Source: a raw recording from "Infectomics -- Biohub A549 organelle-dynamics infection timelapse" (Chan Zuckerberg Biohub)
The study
Live A549 human lung adenocarcinoma cells carrying a fluorescent organelle reporter and a viral-infection sensor are imaged over time on Mantis, a combined label-free and light-sheet microscope. With this marker, uninfected cells and cells given Zika virus (MOI 5) were filmed, six fields each.

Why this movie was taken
It is one field of the uninfected control, with no virus or vehicle added, in a collection made to follow organelles during infection. Top: fluorescence, green = G3BP1 (cytosolic; gathers in stress granules), magenta = mCherry infection sensor. From general knowledge, not the record, such sensors are anchored in the endoplasmic reticulum and move into the nucleus once cut by the viral protease. Bottom: label-free phase of the same field, one plane. 66 frames, 10 min apart, from 3 to 13.83 h after other wells were infected (taking the archive's hours as the first frame); 0.187 µm per pixel. Fluorescence is a projection that may not span the full cell depth, at gamma 0.7 and fixed contrast; the brightest parts can saturate. Bleaching, drift and focus are uncorrected. Fields of one well may overlap.

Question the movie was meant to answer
Without virus, how do the G3BP1 and sensor signals and the cells' shape and position behave over these hours?

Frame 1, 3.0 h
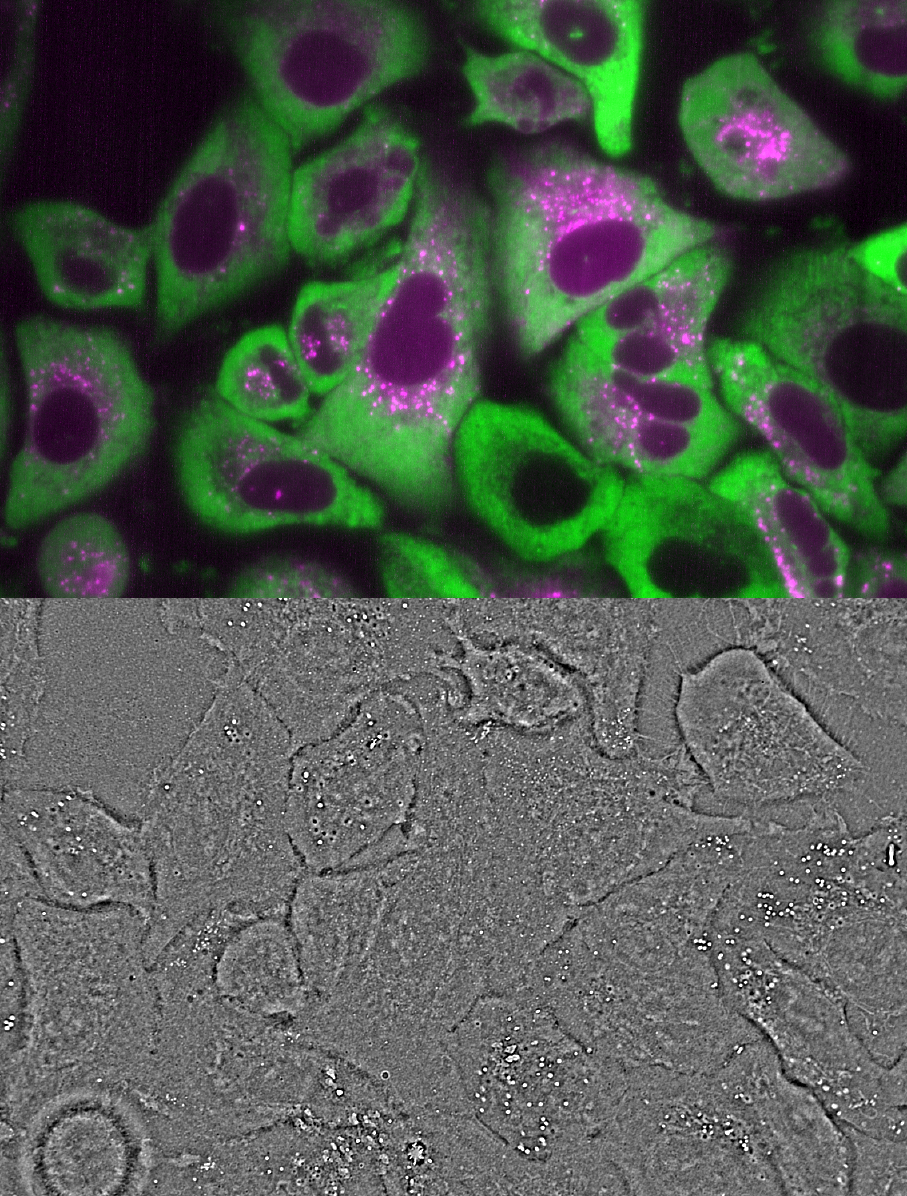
These are A549 cells, an epithelial line derived from a lung adenocarcinoma, spreading and touching in a loose sheet. G3BP1 is an RNA-binding protein that stays dispersed in the cytosol while translation runs normally. When stress stalls initiation, released mRNAs can drive it to condense into stress granules. The sensor should move into the nucleus when cut by viral protease, so this uninfected well tests how both reporters behave without that trigger.

At the start the cells look unstressed: G3BP1 fills the cytoplasm smoothly, is largely excluded from nuclei and forms no obvious granules. Expression varies from cell to cell. The sensor is not a plain ER network. It gathers in bright puncta beside many nuclei, probably lysosomes or late endosomes where acid-resistant mCherry persists, though aggregates are possible. Many nuclei also carry a dim, even sensor signal, either a small nuclear pool or haze from ER above and below, which sets the baseline without virus; a few cells show almost none, suggesting little sensor expression.

Near the top right, a sharp-edged cell has no intact nucleus: puncta crowd among small G3BP1-poor patches, probably condensed chromosomes in prometaphase. One cell holds several nuclei or lobes, consistent with earlier faulty division. Phase shows refractile granules, perhaps lipid droplets or lamellar bodies, and one rounded cell at the lower left, which could be nearing mitosis or poorly attached; a single frame cannot decide.

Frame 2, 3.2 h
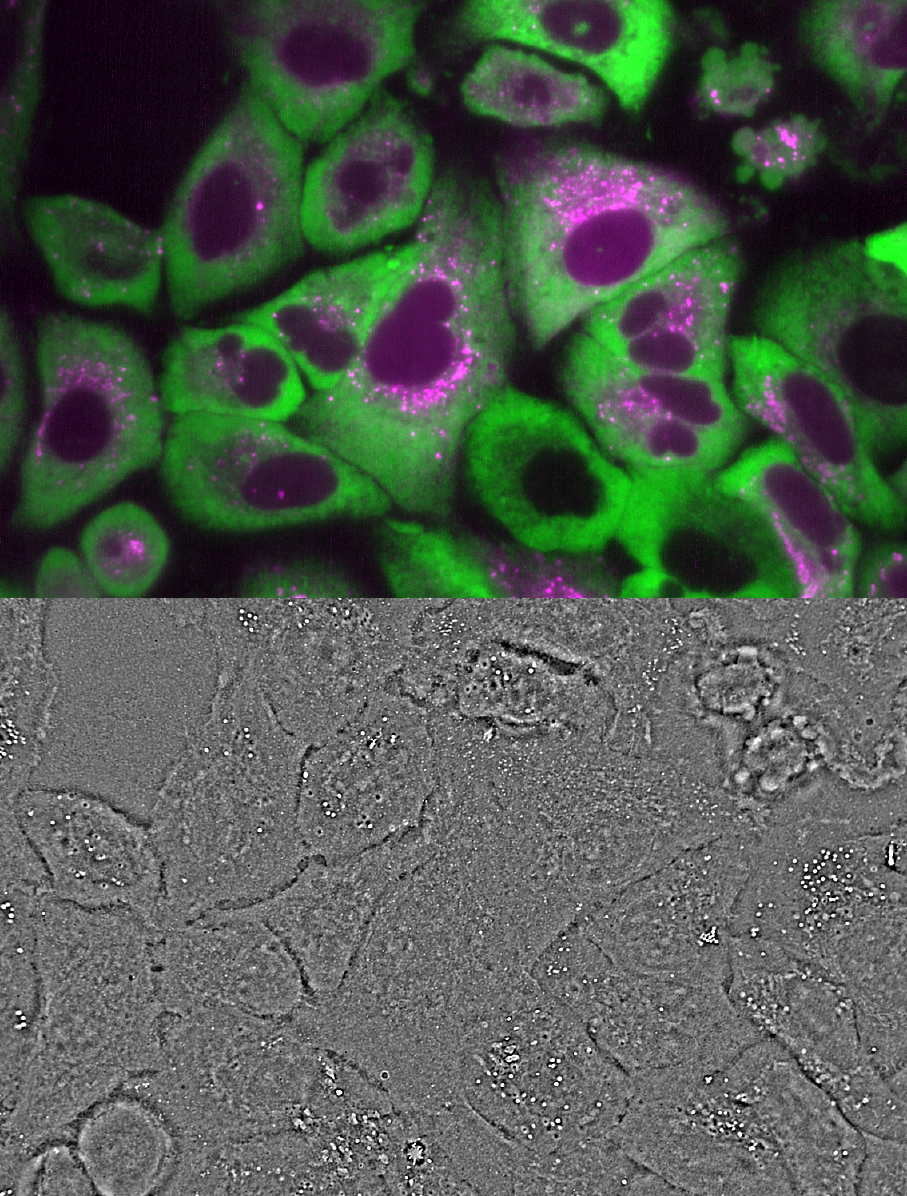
Near the top right, the sharp-edged cell that lacked an intact nucleus at 3.0 h has given way to two rounded, blebbing bodies, most likely its daughters in late cytokinesis. Contractile cortex squeezes cytosol into blebs, which here carry G3BP1, while the sensor puncta stay in the bodies, each of which holds a G3BP1-poor mass that fits a chromosome set. Fragments of an apoptotic cell are less likely but not excluded; re-spreading or persistent shrinkage would tell.

Left of centre, two small compact neighbours flatten and their nuclei enlarge, fitting sisters re-entering interphase. The lower-left rounded cell now has a round companion, perhaps from division, though a neighbour entering the field could explain it. A bright G3BP1 cell at the top withdraws its lobe, ordinary edge motility. Prometaphase to cytokinesis is a lot for ten minutes, so the true gap may be longer.

The supposed multinucleate cell may be two adjoining cells with lobed or paired nuclei, since a faint boundary can be seen. Elsewhere G3BP1 remains diffuse and nuclear sensor signal stays at baseline.

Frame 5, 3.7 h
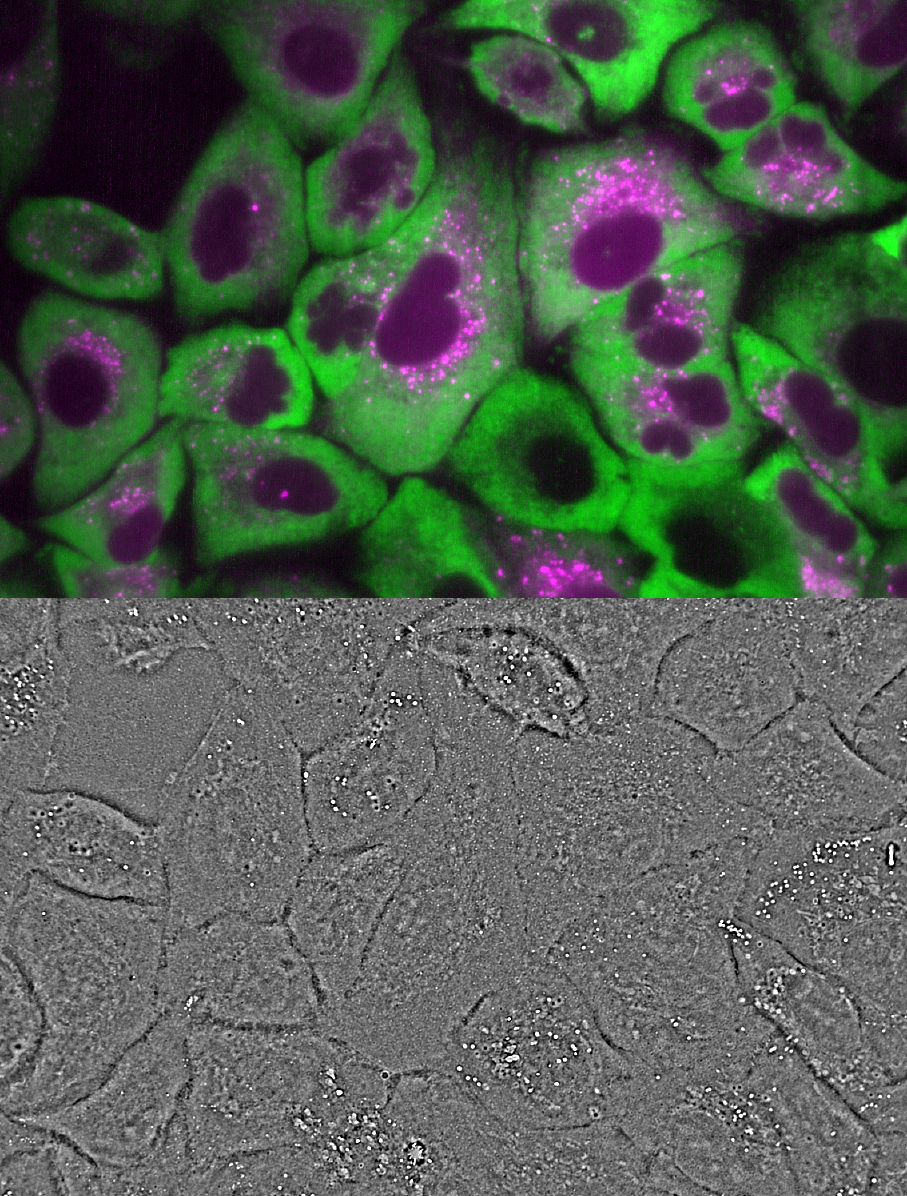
The blebbing pair near the top right were daughters finishing division, not an apoptotic cell. By 3.3 h both have lost their blebs, flattened and enclosed G3BP1-excluding nuclei, and by 3.7 h they have broadened and press against each other. The cortex probably relaxed while new adhesions let each cell spread, rapidly if the ten-minute interval is right.

The lower-left rounded cell also spreads, more gradually, into a polygon with its sensor puncta gathered beside the nucleus. Its companion flattens too, which strengthens the sister-cell reading, though no furrow was seen.

The new daughters have lobed nuclei, as do the pair left of centre and the double-nucleus neighbours near the large central cell. The envelope may have re-formed around incompletely gathered chromosomes; segregation errors are another possibility. Dim sensor signal in the daughters' nuclei shows that this baseline is present soon after division without virus. G3BP1 stays diffuse, so re-spreading provokes no visible stress granules.

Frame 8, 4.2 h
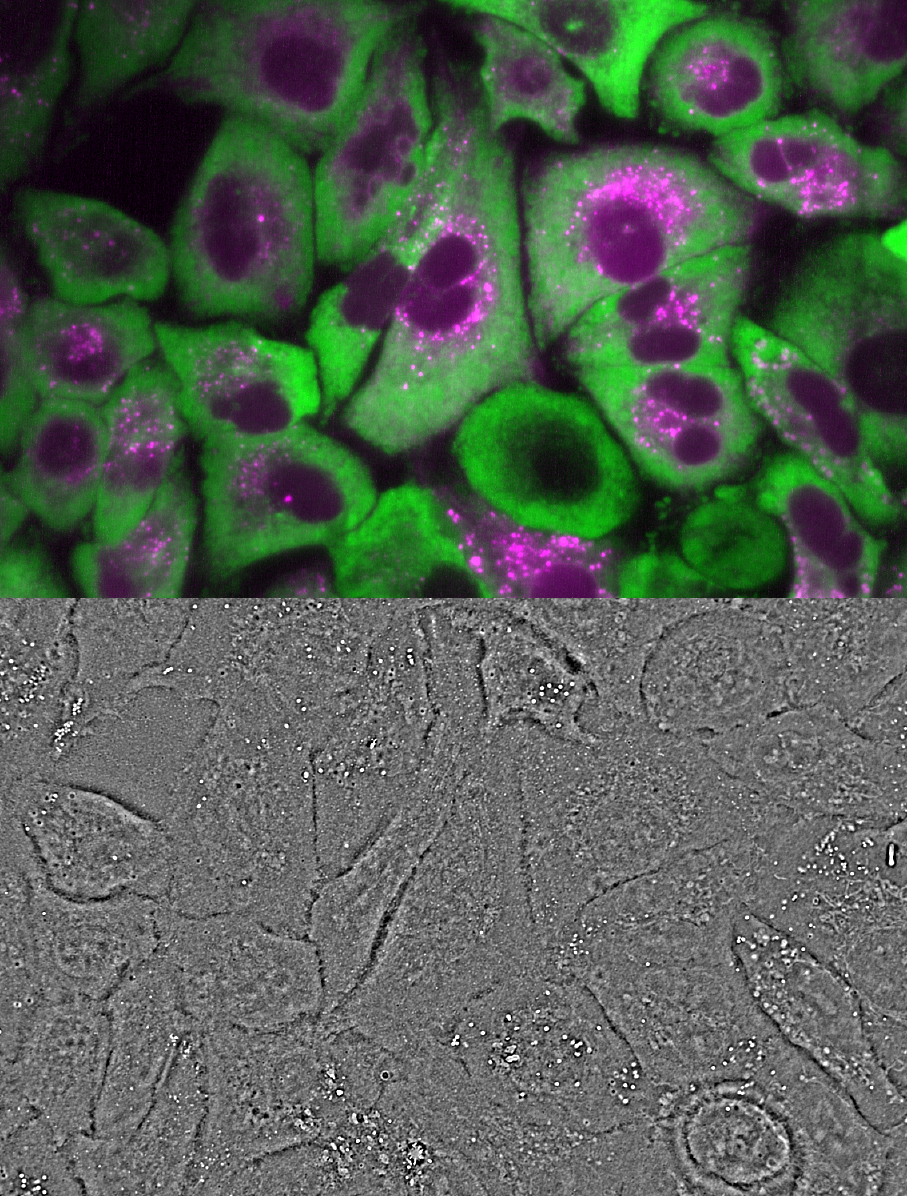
At the left edge, a cell goes through mitosis. Its nucleus is intact at 3.7 h. By 3.8 h it has rounded up, with a narrow bar excluding G3BP1 that fits a metaphase plate edge-on, and by 4.0 h two smaller cells have replaced it, already flattening with nuclei by 4.2 h. Mitosis usually takes longer than this, so the true frame interval again looks longer than stated.

A bright G3BP1 cell at the lower right follows: its dark nucleus persists at 4.0 h, but at 4.2 h the cell is round and refractile, and G3BP1 fills the former nuclear space, suggesting envelope breakdown. The bright G3BP1 specks outside it are probably retraction remnants rather than stress granules.

A cleft now opens between the large central cell and a smaller neighbour with a lobed nucleus, one of the two sisters left of centre, which had spread against it until the two looked like a single cell. The central nucleus deepens its notch into two lobes, by folding or overlap of two nuclei. Elsewhere G3BP1 stays diffuse, and nuclear sensor signal shows no clear rise above baseline.

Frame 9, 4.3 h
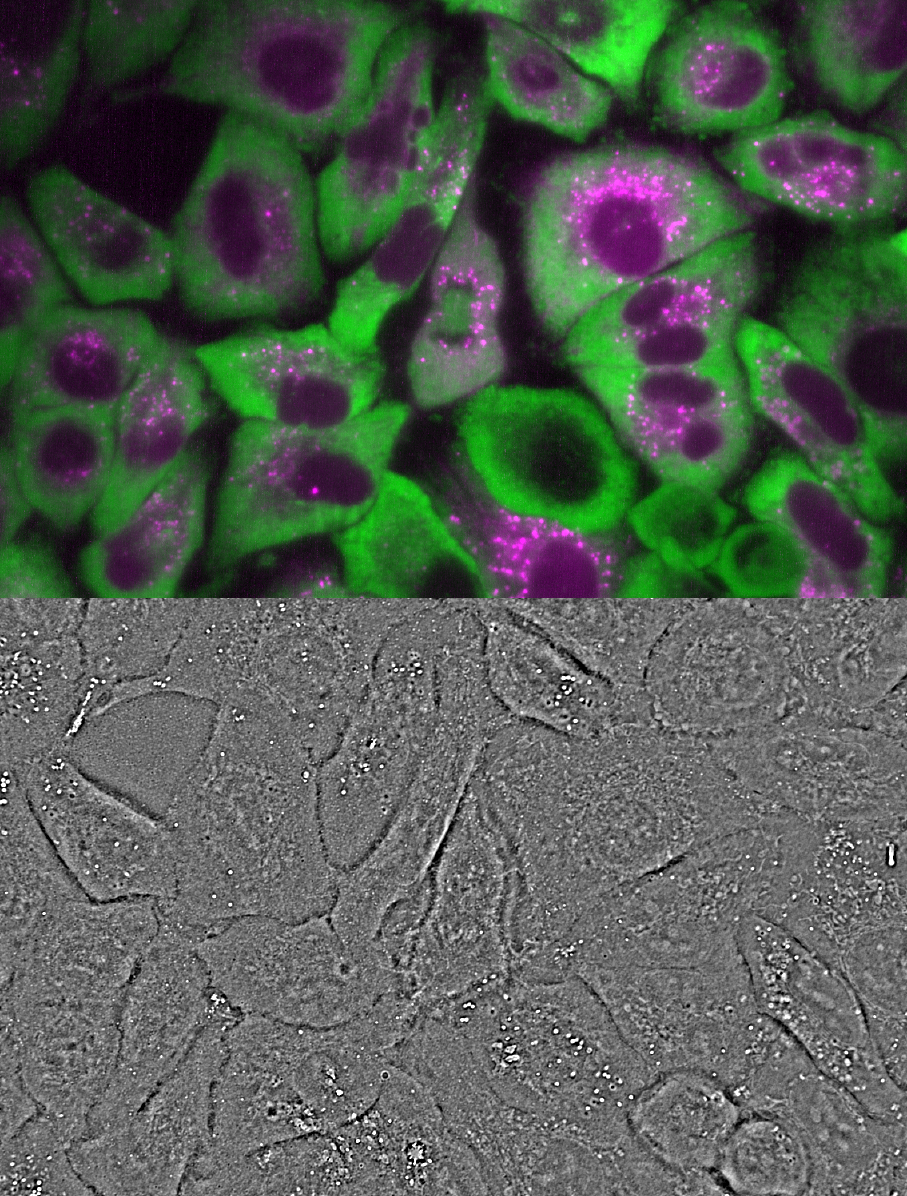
The large central cell has gone from interphase into what looks like anaphase. At 4.2 h its two nuclear lobes still excluded G3BP1. Now the nucleus is gone, and two short G3BP1-poor bars, probably the separating chromosome sets, flank a G3BP1-filled zone where the spindle midzone would lie. The sensor puncta ring this region, consistent with the spindle excluding vesicles. The cell has drawn in its margins, opening gaps to its neighbours, but it stays elongated rather than fully round. Both lobes seem to have fed one spindle, which fits either a folded nucleus or two nuclei dividing together.

The lower-right mitotic cell has become two rounded bodies pressed together, supporting the earlier reading of envelope breakdown. Going from intact nucleus to anaphase usually takes longer than ten minutes, again suggesting a longer true interval.

The dividing cell also carries a diffuse sensor haze that is clearly weaker in the midzone than in the surrounding cytoplasm, although G3BP1 is as strong there as elsewhere. Freely soluble mCherry should enter as G3BP1 does, so most of the haze is probably ER-bound sensor kept out of the spindle, and any release from the nucleus is too small to see. G3BP1 forms no obvious stress granules, even in dividing cells.

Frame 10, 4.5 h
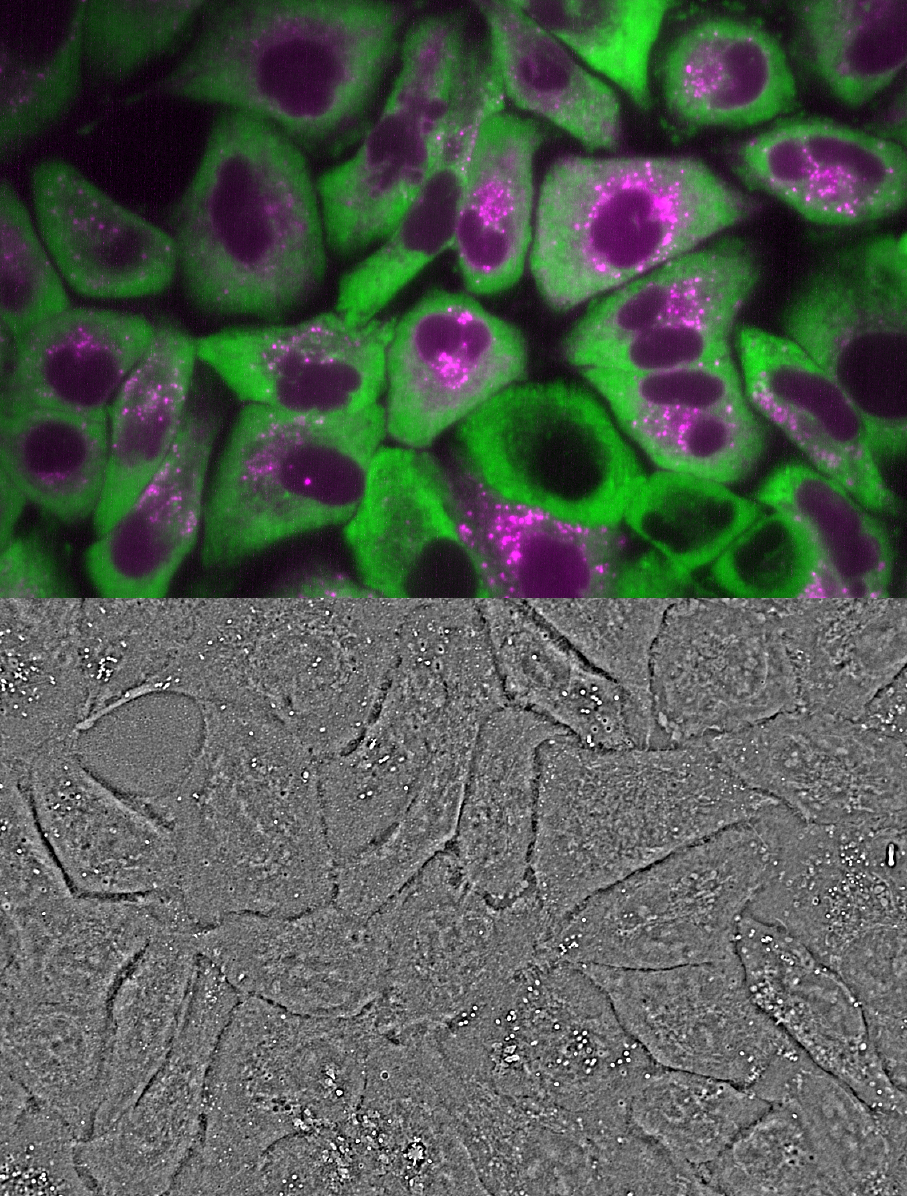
The large central cell has finished dividing. Its anaphase chromosome sets now lie in two separate daughters, each with a re-formed, G3BP1-excluding nucleus. Two daughters, each with one notched nucleus, mean the mother's lobes passed through a single division; early G1 nuclei are often notched where chromosomes gathered around the spindle pole. Both daughters inherit sensor puncta, which leave their spindle-surrounding arrangement and cluster beside the nuclei, probably drawn toward centrosomes by dynein.

The cytoplasmic sensor haze is about as strong as it was in anaphase, and the new nuclei already show a dim level like the mother's. The nuclear baseline is therefore back within one frame of envelope re-formation, by import of a small soluble pool or simply as ER re-covers the nucleus above and below, and no virus is needed.

The lower-right pair also flattens and regains nuclei, confirming division; it shows almost no sensor signal. In the large cell beside the upper daughter, puncta spread from a cap to around a nucleus that has become indented, perhaps as the centrosomal region shifts. G3BP1 still forms no obvious stress granules.

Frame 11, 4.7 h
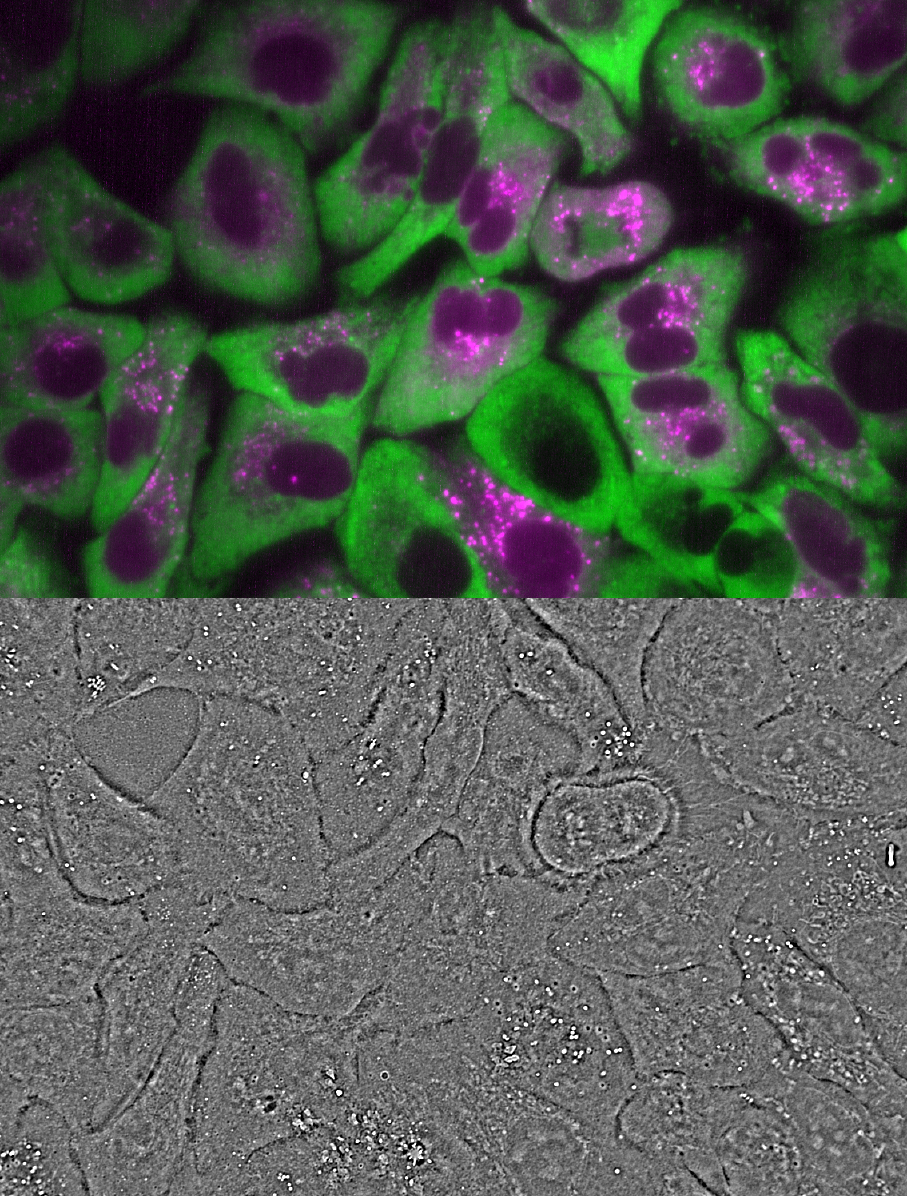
The large cell beside the upper of the recent daughters has gone from an intact nucleus to late anaphase. Its margins have pulled in, leaving what look like fine retraction fibres in phase, and two G3BP1-poor bars, the separated chromosome sets, flank a G3BP1-filled midzone. Opposite sides dip inward, probably an early cleavage furrow where anaphase signals build an actomyosin ring. In hindsight, the indented nucleus and spreading puncta at 4.5 h were probably prophase.

Sensor puncta lie outside the midzone, more of them at one pole, so inheritance may be unequal. The diffuse sensor haze is weak there too, while G3BP1 is as strong as in the rest of the cell. This second cell repeats the pattern seen in the central cell and supports haze that is mainly ER-bound sensor excluded from the spindle.

The central cell's daughters keep spreading, their nuclei enlarging and becoming more deeply lobed. G3BP1 still forms no obvious stress granules.

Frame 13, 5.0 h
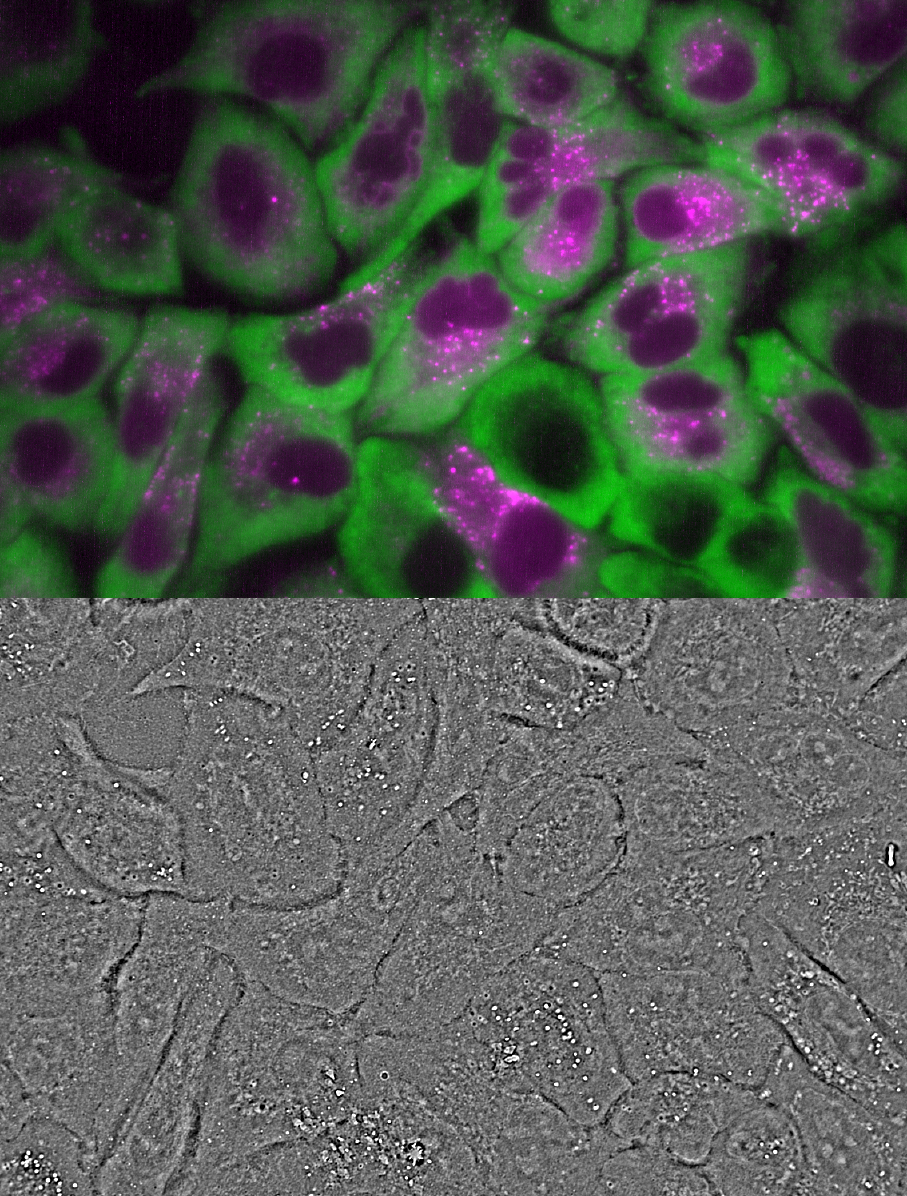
The cell in late anaphase completes its division and its daughters return to interphase. By 4.8 h two separate cells each enclose a G3BP1-excluding nucleus, and by 5.0 h both have flattened and their nuclei have enlarged, as expected when chromatin decondenses and nuclear import resumes. Sensor puncta first lie on the side of each nucleus facing away from the sister, where the old spindle poles and centrosomes would be. Both daughters receive substantial clusters, so my suggestion of unequal inheritance looks weaker.

The central cell's upper daughter, which borders them, spreads a thin lamella into the space they vacated. Its nucleus deepens from two lobes into several within half an hour of its own division, perhaps because chromatin reassembled around the centrosomal region or because cytoskeletal forces reshape it during spreading.

At the top edge, the bright G3BP1 cell, still spread at 4.8 h, has rounded and become refractile. It may be entering mitosis, but too little is in view to exclude detachment. G3BP1 still forms no obvious stress granules, and nuclear sensor signal shows no clear rise.

